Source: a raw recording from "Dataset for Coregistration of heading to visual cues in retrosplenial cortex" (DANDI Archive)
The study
The authors image calcium activity in mouse retrosplenial cortex, in local neurons or incoming axons, to ask how this region aligns the sense of heading with visual landmarks. Awake, head-fixed mice walk in an air-floated circular chamber with wall cues; a motor turns the chamber, changing heading relative to the cues while the head stays still.

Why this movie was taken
It is one of many recordings, not chosen for what it shows, from a session with identical cues on opposite walls. Female mouse SKKS091 (TITL-GCaMP6s, Slc17a7-Cre) expresses GCaMP6s in excitatory neurons, so cell bodies and neuropil brighten when neurons fire. One grayscale two-photon panel, 1.82 µm pixels, about 690 µm across. The clip has 180 frames, 0.3 s apart (0 to 53.7 s), each averaging three raw frames, which blurs faster changes. The chamber is still until 3.8 s, then turns at about 20 degrees/s from 3.9 s to the end. Heading starts at -26 degrees and returns there at 21.6 and 39.3 s. Whether the lights were on is not recorded. Contrast is fixed; light smoothing was applied, motion and bleaching were not corrected, and the view may be rotated or mirrored. This is a short excerpt (540 of 7550 raw frames).

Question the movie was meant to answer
Does the activity of individual retrosplenial neurons vary with chamber movement or with heading relative to the two identical cues, and if so, how?

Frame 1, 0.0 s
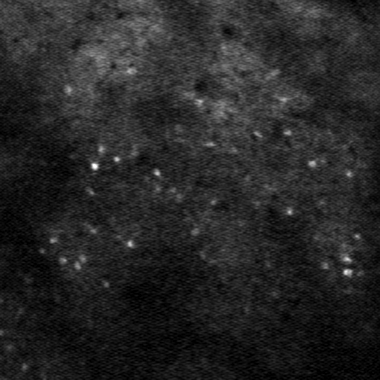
Retrosplenial cortex combines visual landmark input with head-direction signals, relayed largely through the anterior thalamus, and is thought to help anchor the sense of heading to the surroundings. Here its excitatory neurons carry GCaMP6s: spikes let calcium in through voltage-gated channels, the sensor binds it and brightens, then fades over a second or more, so each burst leaves a trace that outlasts the spikes. Turning the chamber around a fixed head moves the cues with little vestibular signal of rotation. Because the opposite cues are identical, a cell driven by the view alone should respond twice per turn, 180 degrees apart, whereas a true heading cell should respond once. A cell tied to movement should change at rotation onset whatever the heading.

For now the chamber is still at -26 degrees. A few dozen compact spots, roughly 10–15 µm across and probably small cell bodies, stand out from the dim majority, some in loose clusters. Diffuse neuropil, the mesh of dendrites and axons, glows more strongly on one side of the field, and the round dark gaps in it are probably blood vessels. The signal is sparse, but one frame cannot separate recent firing from high resting GCaMP6s; this is the baseline for comparison.

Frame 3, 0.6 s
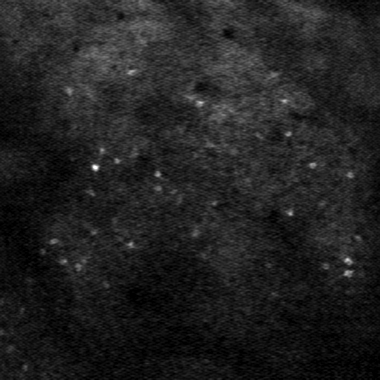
The population is probably settling from activity that preceded the clip: with the chamber still and heading fixed, the neuropil dims by about 15% and several cell bodies fade over both 0.3 s steps, while none clearly lights up. The neighbour of the brightest cell loses much of its signal, and some faint spots nearly merge into the background. A gradual loss with no new onsets fits calcium being pumped out and GCaMP6s releasing it after firing slows.

The brightest cell and the upper member of the close pair at the far side of the field hold nearly steady, whereas the lower member loses about a third of its signal, so the fading is uneven even between adjacent cells. The steady ones may still be firing, or may simply have high resting fluorescence.

The whole tissue also shifts by about 2 µm, so the brain is moving slightly; if it also moved in depth, small cells would slip partly out of focus and mimic a fall in calcium. Either way, these changes precede rotation and cannot reflect chamber movement or a change in heading.

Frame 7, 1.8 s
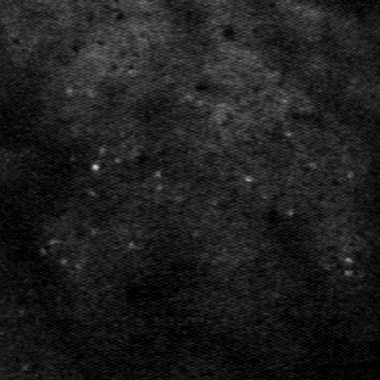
One excitatory neuron in the middle of the field has just fired, probably a short burst, while most of its neighbours keep quieting. Its cell body is barely distinguishable from the neuropil at 1.2 s, stands out by 1.5 s and is still bright at 1.8 s. A rise within one 0.3 s step fits spike-driven calcium entry.

Elsewhere the cell beside the large vessel and several scattered cells drop toward background over about a second, the slower course expected as calcium is cleared and GCaMP6s releases it. The brightest cell and the close pair now dim too, so some of their earlier signal was probably recent firing rather than resting fluorescence alone. The vessel gaps stay distinct and the new cell is compact, which makes focus drift a less likely sole explanation, though small depth shifts remain possible.

The chamber is still stationary at -26 degrees, so neither rotation nor a heading change triggered this event; spontaneous or behaviour-related firing is possible.

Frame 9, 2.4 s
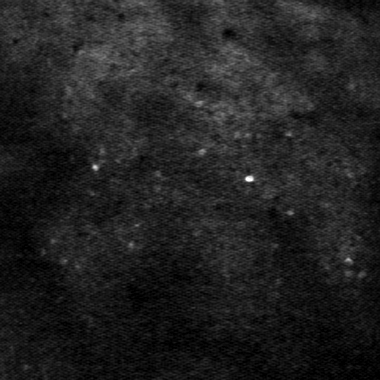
The neuron that began firing near 1.5 s is still being driven. Its cell body brightens at 2.1 s and again at 2.4 s, overtaking the previously brightest cell. GCaMP6s takes a few tenths of a second to peak after a spike, but a climb lasting almost a second more likely reflects repeated spikes whose calcium adds up faster than it is cleared. The earlier "short burst" now looks more like sustained firing, or several bursts.

A few other neurons join weakly: one toward the neuropil-rich side emerges at 2.1 s and strengthens by 2.4 s, a small group nearby appears faintly, and a cell beside the close pair brightens. Meanwhile the former brightest cell, the lower cell of that pair and two mid-field cells keep dimming. Such opposite changes among neighbours argue for a turnover of active cells rather than a shared focus shift or population-wide drive. Heading is still fixed and the chamber still, so this is activity without rotation.

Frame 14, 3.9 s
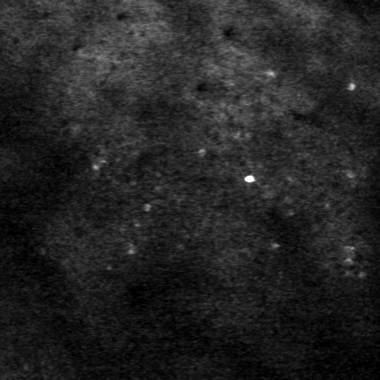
The excitatory network is becoming more active just before rotation begins: neuropil brightens by about 10% from 2.4 to 3.9 s, recovering part of its earlier loss, and more cells switch on than off. The mid-field neuron stays strongly active: its cell body remains at the top of the display range, which could hide a further rise, and at 3.0 s a thin process leading away from it is faintly visible, probably a calcium-filled dendrite.

Several neurons join between 2.7 and 3.3 s. A far-side cell brightens steeply at 3.0 s and keeps climbing, while one in the neuropil-rich region emerges near 3.3 s and strengthens through 3.9 s. A neighbour of the formerly brightest cell, a cell just above the close pair and one toward the opposite side also appear. The cell that emerged near 2.1 s toward the neuropil-rich side stays lit to 3.9 s, probably through repeated spikes, whereas the brightest cell at the start continues to dim.

These onsets precede rotation, and the chamber has only just started turning at 3.9 s. Cells already lit now therefore cannot be credited to movement or a new heading; spontaneous or behaviour-linked input is more likely.

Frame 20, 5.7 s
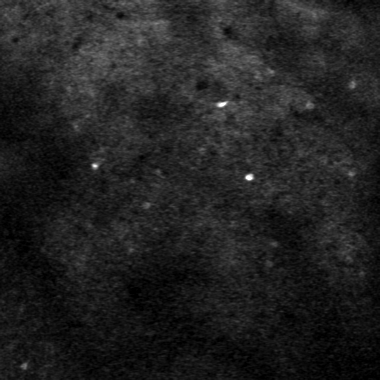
Chamber rotation brings no strong population-wide surge. The neuropil brightens by only about 8% to a peak at 4.5 s, extending a climb that began before the turn, and is back down by 5.7 s; a small shared response to movement could hide in that. Meanwhile excitatory neurons switch on one by one as others fall silent. The clearest recruit, beside a mid-field vessel, first shows at 4.5 s, when heading has shifted only about 12 degrees, and climbs through 5.7 s, so it is probably firing repeatedly. The cell that was brightest at the start, one of a pair on the opposite side, rebounds by 4.8 s after fading, while its neighbour eases. Others emerge from about 5.1 s in the neuropil-rich region and near 5.4 s in a far corner.

The far-side cluster and several scattered cells dim over 1–2 s, consistent with calcium clearance. The mid-field neuron stays bright, but its saturated area shrinks slightly by 5.7 s, hinting that firing is easing.

Staggered onsets argue against one dominant movement signal, but heading preference and ongoing turnover both remain possible. If heading drives the vessel-side cell, it should fire again near 22.2 s; if the view alone does, also near 13.4 s.

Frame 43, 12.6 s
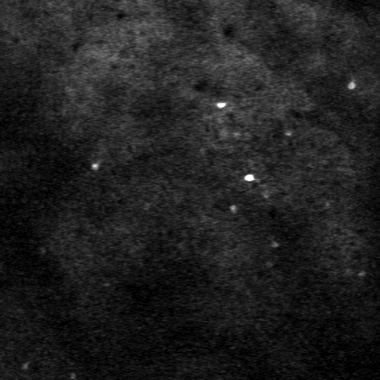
Most of the active set turns over slowly during this third of a turn, while a few neurons keep firing through it. The vessel-side cell stays near display maximum from 5.7 to 12.6 s, about 140 degrees of rotation. Calcium should clear within a few seconds, so it is probably spiking repeatedly. This activity is too broad for narrow heading tuning, and if it never switches off, the return test I proposed loses force.

The mid-field neuron eases at 6.9–8.4 s, then recovers by 9.0 s with a process visible again at 12.6 s, so its firing probably slowed and resumed. The bright cell of the opposite-side pair also dips near 7.8 s, but the vessel-side cell does not, making a field-wide focus shift less likely.

Recruits are staggered: two cells appear by 6.9 s, another emerges at 8.4–9.0 s and strengthens to about 11 s. The far-side cell that lit before rotation fades to 9–10 s, then climbs again to 12.6 s. Its first bout came at the starting heading with the chamber still, and the cues now nearly repeat that view half a turn on, so a response to the view is possible.

The vessel-side cell, inconspicuous at rotation onset, is bright under this nearly identical view. View alone does not explain it, though lingering activity could.

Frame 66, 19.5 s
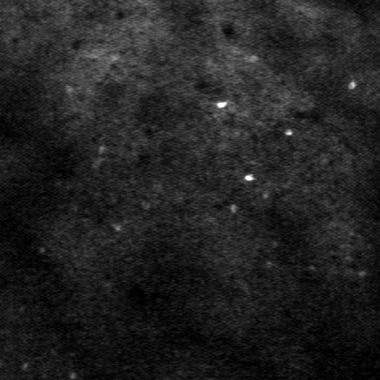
The population is still reshuffling cell by cell as heading turns another 140 degrees. The neuron between the mid-field cell and the far edge, already lit weakly since about 6 s, strengthens by 13.8–15.0 s and stays bright to 19.5 s apart from a dip, so it is probably firing repeatedly. A small neighbour of the mid-field neuron also lights at 12.6–13.2 s, peaks near 15 s and fades by about 18 s. On the opposite side, the bright cell of the pair fades to near background by 17.4 s. That is slow for calcium clearance alone, so its firing probably tapered off. Another cell emerges nearby at about 19 s.

The vessel-side and mid-field neurons stay bright throughout. The former has now been active for about 280 degrees of rotation, which argues further against narrow heading tuning, though saturation could hide modulation.

At 16.2 s several cells dim together and recover by 17.1 s, while the vessel-side cell looks larger; a small depth shift is likelier than shared silencing.

If heading drives the neuron between the mid-field cell and the far edge, it should be bright again from about 32 to 37 s; if view alone does, also from about 23 to 28 s. For the mid-field neighbour the matching peaks would fall near 33 s and 24 s.

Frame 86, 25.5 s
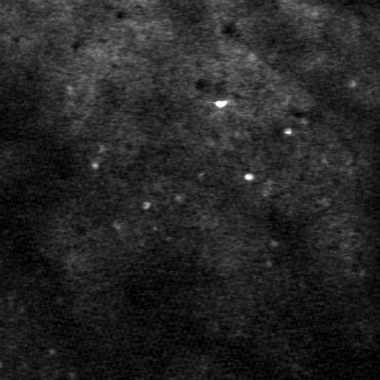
Completing one turn does not reset the network: the excitatory population returns to its starting heading and view at 21.6 s with a different active set. The vessel-side cell, inconspicuous as rotation began, is now bright at the same heading. Heading or view alone therefore cannot explain its activity; persistent firing, or a slow movement- or behaviour-linked drive, fits better.

Turnover continues around it. The cell that appeared near 19 s strengthens at 20.4 s and is faint by 25.5 s, while the far-edge cell also fades. A neighbour toward mid-field, which had a bout at about 3–5 s, comes on again by 22.5 s and stays lit, probably through repeated spiking. One member of the opposite-side pair brightens abruptly from 25.2 s. This is the cell that was brightest at the start and rebounded by 4.8 s. It is about 3 s late for a heading-locked return and also fired strongly near 11 s, so its bouts do not follow one heading.

Several cells dim together at 21.6 s and recover by 22.5 s, suggesting brain motion. At 25.5 s the vessel-side cell enlarges and shows a process, from extra calcium or a depth shift. The neuron between the mid-field cell and the far edge never fully switches off and is bright again from 22.5 s, inside its view-driven window; the mid-field neighbour stays weak through its own.

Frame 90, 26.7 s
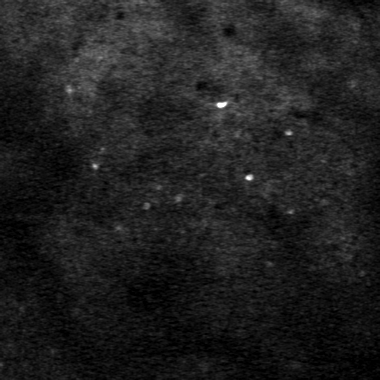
Most signals ease together over this 1.2 s as heading advances about 24 degrees: the neuropil falls by about a sixth, and the mid-field neuron and many lit cells dim with it. So broad a fall more likely reflects brain motion in depth than shared silencing, although a real drop in network drive could add to it. The neuron between the mid-field cell and the far edge dims steadily from 25.8 s within this general fall, so its decline is not good evidence that its own spiking has slowed. The nearly identical view is now coming round again, and the cell was bright when this interval began; the fall cannot be counted against a view-driven response.

Motion is not the whole story, because a few neurons go the other way. A cell below the mid-field neuron appears at 25.8 s and persists, and a faint one emerges at 26.4 s near the fading cell. The vessel-side neuron stays saturated while its process becomes less distinct, and the pair member that came on from 25.2 s remains lit.

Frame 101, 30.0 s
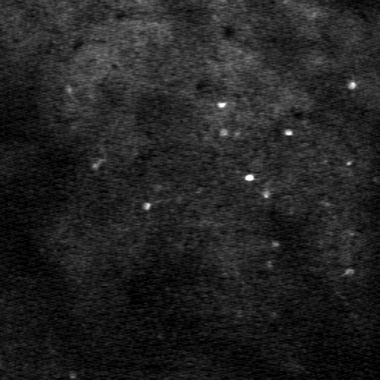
The active set broadens again as heading advances about 66 degrees, at first cell by cell and then as a group. At 30.0 s at least four neurons jump within one 0.3 s step: a far-edge cell already rising since about 28.2 s, the larger of two cells just below the vessel-side neuron, the lower member of the far-side close pair, and a cell toward the opposite-side pair that shows a thin process, probably a dendrite. Shared input is possible; a depth shift could add to the step.

The neuron between the mid-field cell and the far edge rebounds from 27.3 s and stays bright to 30.0 s, probably through renewed spiking. It has thus been bright through most of its view-driven window and a little past it, which leaves its tuning unresolved.

The neighbour of the mid-field neuron emerges at 27.3 s and strengthens. Its last bout peaked near 15 s, so it returns at a broadly similar heading about one turn later, a hint of heading preference. The far-edge cell also climbed at a similar heading near 13 s, but it fired before rotation as well, at the starting heading.

A small far-edge cell peaks near 28.5 s and eases, the lit pair member dims, and the vessel-side cell's saturated area shrinks from 28.8 s, so its long activity may be easing. Such opposing changes argue against focus drift alone.

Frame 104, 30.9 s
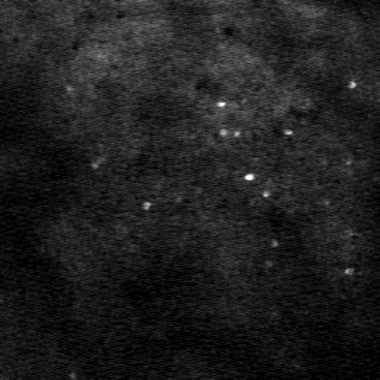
Activity keeps passing between individual neurons over these 18 degrees of rotation: several lit cells ease while one gains. Below the vessel-side cell, the fainter of two adjacent neurons, lit earlier near 3 s and 20–23 s, brightens again and is distinct by 30.9 s, while its larger partner changes little after switching on at 30.0 s. A climb over several tenths of a second fits a short run of spikes.

The neuron between the mid-field cell and the far edge falls markedly by 30.6 s and stays lower, so its renewed firing has probably slowed. A continued low level would make a return at 32–37 s a useful heading test. The opposite-side pair and the small far-edge cell also fade, and the vessel-side cell shrinks slightly.

The cell toward the pair dims, and its probable dendrite nearly vanishes by 30.3 s. Thin dendrites clear calcium faster than cell bodies, but a small depth shift could also hide one. The mid-field neuron stays saturated, and the far-edge cell and lower close-pair member that jumped at 30.0 s remain lit, so those onsets were not one-frame flickers.

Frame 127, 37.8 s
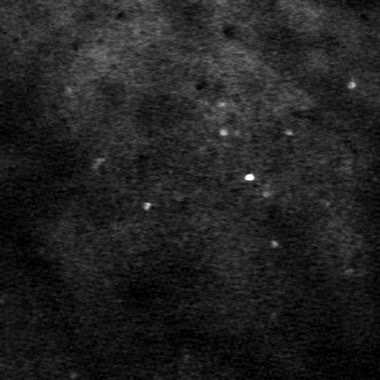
The vessel-side neuron winds down after roughly 25 s of strong activity. Its cell body is still bright at 32.1 s, then falls stepwise to a faint spot by 36.6–37.8 s. That is slower than calcium clearance alone, so its firing probably tapers off. The larger of the two cells just below it wavers but stays lit, brightest near 35 s, while its fainter partner drops at 33–33.6 s and partly recovers near 35 s. The lasting fall of the vessel-side cell beside a lit neighbour argues against simple focus loss. The vessel-side cell was bright at these headings one turn earlier, and the chamber is still turning at the same speed, so neither heading nor steady movement alone explains its activity.

The neuron between the mid-field cell and the far edge stays mostly weak from 32 to 37.8 s, the headings at which it was bright one turn earlier, so that bout did not recur with heading. The mid-field neuron's neighbour is near its peak at 30–33 s, about one turn after its bout near 15 s, then eases to 37.8 s.

The mid-field neuron remains near display maximum, and the far-edge cell fades only modestly. Several cells dip together at 33.6 and 36.6 s and rebound, probably from brain motion.

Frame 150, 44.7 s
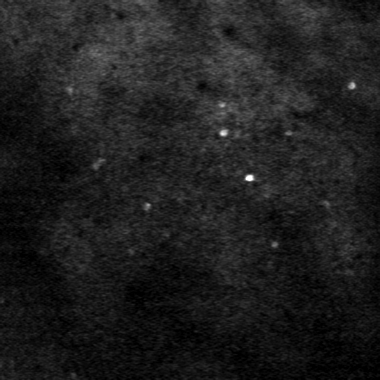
The vessel-side neuron fires again after only a brief lull. Its cell body is faint at 38.4 s, jumps at 38.7 s, stays clear to about 42.6 s and fades by 44.7 s. That is long enough to suggest repeated spiking followed by calcium clearance. The return falls close to the starting heading, roughly 20–30 degrees before the heading where it first appeared at 4.5 s. Some heading preference on top of a slower drive is therefore possible, but one recurrence could be chance. If view alone drove this bout, it should recur near 47.5 s.

The larger cell just below strengthens later, climbing from about 39.6 s to a peak near 42.0 s and staying bright to 43.8 s. These neighbours are thus offset in time, which a shared focus shift would not explain.

The opposite-side cell that was brightest at the start has another bout, rising from 38.7 s to a peak at 42.0 s and fading by 44.7 s, at a heading different from its earlier ones near 5, 11 and 26 s. The mid-field neuron stays near display maximum, so modulation of its core is hidden. Its neighbour sinks into the neuropil, and the cell toward the opposite-side pair dims gradually, probably as its firing slows.

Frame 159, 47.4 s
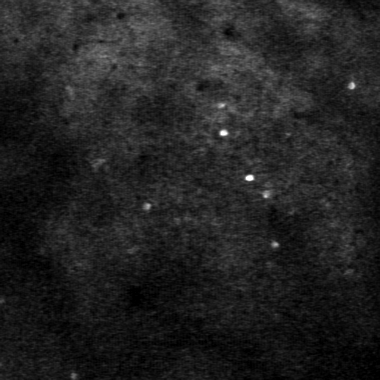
The mid-field neuron's neighbour fires again after sinking into the neuropil. It is faint by 45.6 s, wavers through 46.8 s, then brightens sharply by 47.4 s, so weak or intermittent activity probably gives way to a stronger burst. This is its third bout, after those at about 13–17 s and 28–33 s, so it has fired about once per turn, with onsets at headings of roughly 100 to 165 degrees. Half a turn before each return, near 22–24 s and 38 s, when the identical cue presented nearly the same view, it was only weakly active. That favours heading over view alone, but slow firing that happens to repeat about every 17 s would look the same.

The larger cell below the vessel-side neuron fluctuates but stays bright, and a cell beyond the mid-field neuron's neighbour strengthens after 46.2 s. A few faint cells toward the opposite side are just appearing at 47.4 s. The neuron between the mid-field cell and the far edge is weak, as it mostly has been since about 41 s, so its view-matched bout did not recur either. The vessel-side cell stays weak, flickering without a clear rise, as its view-driven window opens. A slight depth shift may contribute, yet the steadiness of most other lit cells makes it unlikely to explain the neighbour's jump.

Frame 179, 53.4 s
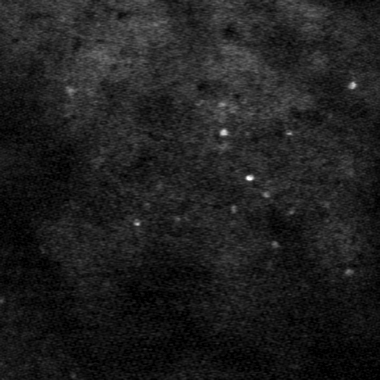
A small group of neurons joins almost together as this stretch begins: between about 47.4 and 48.6 s, five or more cells between mid-field and the opposite side come on, as the mid-field neuron's neighbour climbs to its strongest level yet. Shared input could recruit them, since several others do not brighten. The heading is close to that of the 30.0 s group, but most members differ, and two cases could be chance. The neighbour stays bright to about 50 s, then declines to 53.4 s; repeated spiking probably sustained it, and a bout of roughly 80 degrees would imply broad tuning if heading drives it.

The mid-field neuron itself weakens by about a third to 51 s and recovers by 52 s. The larger cell below the vessel-side neuron likewise falls from 48.9 to 51 s and rebounds. Because the far-edge cell and several recruits stay bright or rise meanwhile, focus drift alone is unlikely.

On the opposite side, one cell fades as another nearly 40 µm away rises from 47.7 to 51.3 s and stays lit. Four other cells brighten around 51.6–52.2 s. The vessel-side cell shows no clear new bout around 47.5–48 s, which counts against view alone.

After nearly three turns, neither motion nor view alone explains this turnover. The neighbour's once-per-turn bouts are the best hint of heading preference, but there are too few repeats to separate it from slow, ongoing activity.

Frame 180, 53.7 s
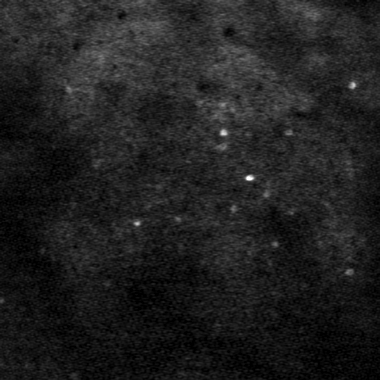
The excitatory population barely changes over this last 0.3 s, during which heading advances only about 6 degrees. GCaMP6s decays too slowly for most cells to lose their signal in one step, so the steady cells do not show whether each is still spiking. The mid-field neuron is still at display maximum at its core, the larger cell below the vessel-side neuron stays bright, and the mid-field neuron's neighbour is faint, consistent with its bout having ended.

A small cell directly below that larger one, not the partner beside it, looks slightly clearer, while a small cell toward the far edge looks dimmer and more diffuse. Single-step differences like these could be noise or a slight depth shift, so neither is a firm onset or offset.

The clip therefore ends mid-turnover, after about 2.8 turns. It shows no strong response shared across the population at rotation onset. One cell, the mid-field neighbour, fired about once per turn, but three bouts do not establish heading tuning; more turns with motion-corrected traces would be needed to test that.

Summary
Retrosplenial cortex combines visual landmarks with head-direction input. Here its excitatory neurons report spiking through GCaMP6s, whose slow decay lets each bout outlast its spikes. Several dozen cell bodies stood out at 0 s, but many faded within 2 s, before others were recruited, still ahead of the turn at 3.9 s. The mid-field neuron began firing at about 1.5 s and stayed bright to the end, apart from easing at about 7–8.5 s and near 51 s; display saturation could hide other modulation.

Rotation brought at most a slight shared rise: neuropil peaked about 8% higher at 4.5 s, on a climb already under way. Neurons otherwise switched on and off mostly one at a time, with small groups joining at 30.0 s and 47.4–48.6 s. The vessel-side cell appeared at 4.5 s, stayed strongly active for roughly 25 s, sank to a faint spot by 36.6–37.8 s and fired again at about 38.7–44 s. The larger cell below it came on at 30.0 s and was still bright at 53.7 s. The mid-field neuron's neighbour had bouts around 13–17, 28–33 and 47–52 s. Brief dips shared by several cells, as at 16.2, 21.6, 27.0 and 36.6 s, probably reflect brain motion.

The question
Only partly. Individual neurons clearly varied, but no cell is shown to follow movement or heading. The mid-field neuron started before rotation (bright by 1.8 s), and recruits around 4.5–5.7 s were staggered, so no strong movement-onset signal was evident. Three of four other clips from this dataset do brighten field-wide by about 28–39% within a second of rotation onset, one of them from this mouse, so such a response can occur. The vessel-side cell was faint at rotation onset (3.9 s), bright at the same heading at 21.6 s and faint nearby at 37.8 s, so neither heading nor view alone explains it.

The best hint of heading is the mid-field neighbour, which fired once per turn, peaking near 15.0, 30.6 and 48.6 s at headings within about 40 degrees of each other, and only weakly half a turn away, when the view was similar. Its bouts are 15.6 and 18 s apart against 17.7 s per turn, so a slow rhythm could mimic tuning. In another clip of the same mouse and matching field, with the same kind of cues, its position, like those of the mid-field neuron and far-edge cell, stayed dark through nearly three turns. Any heading response is therefore not constant, unless the imaging depth differed. Few turns, saturation, motion and unknown lighting prevent a firmer answer.

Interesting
1. Two neurons stayed bright for tens of seconds while others flickered. Slow network, behavioural or intrinsic drive could sustain their firing. I am fairly confident of the prolonged signal but less sure of its cause. Unusual calcium handling is possible, though the mid-field position was dark in the matching clip, which argues against permanent overload if the depth matched. Unsaturated traces alongside running and pupil records, or targeted electrical recording, would test this.

2. The number of bright cells fell sharply in the first two seconds and neuropil lost about a quarter of its signal, with the chamber still; part of it then returned before the turn. A change in arousal or locomotion could quiet and re-engage the population. The fall is clear, though a depth shift may contribute. Aligning motion-corrected activity to behaviour across many stationary periods would separate these.

3. The vessel-side cell and the larger cell below it were offset: the lower one came on at 30.0 s as the upper declined, and climbed to its 42.0 s peak after the upper had jumped at 38.7 s and eased. This might reflect local inhibition or different inputs, but two episodes are weak evidence. Cross-correlation over the full recording, then single-cell photostimulation, could test for interaction.

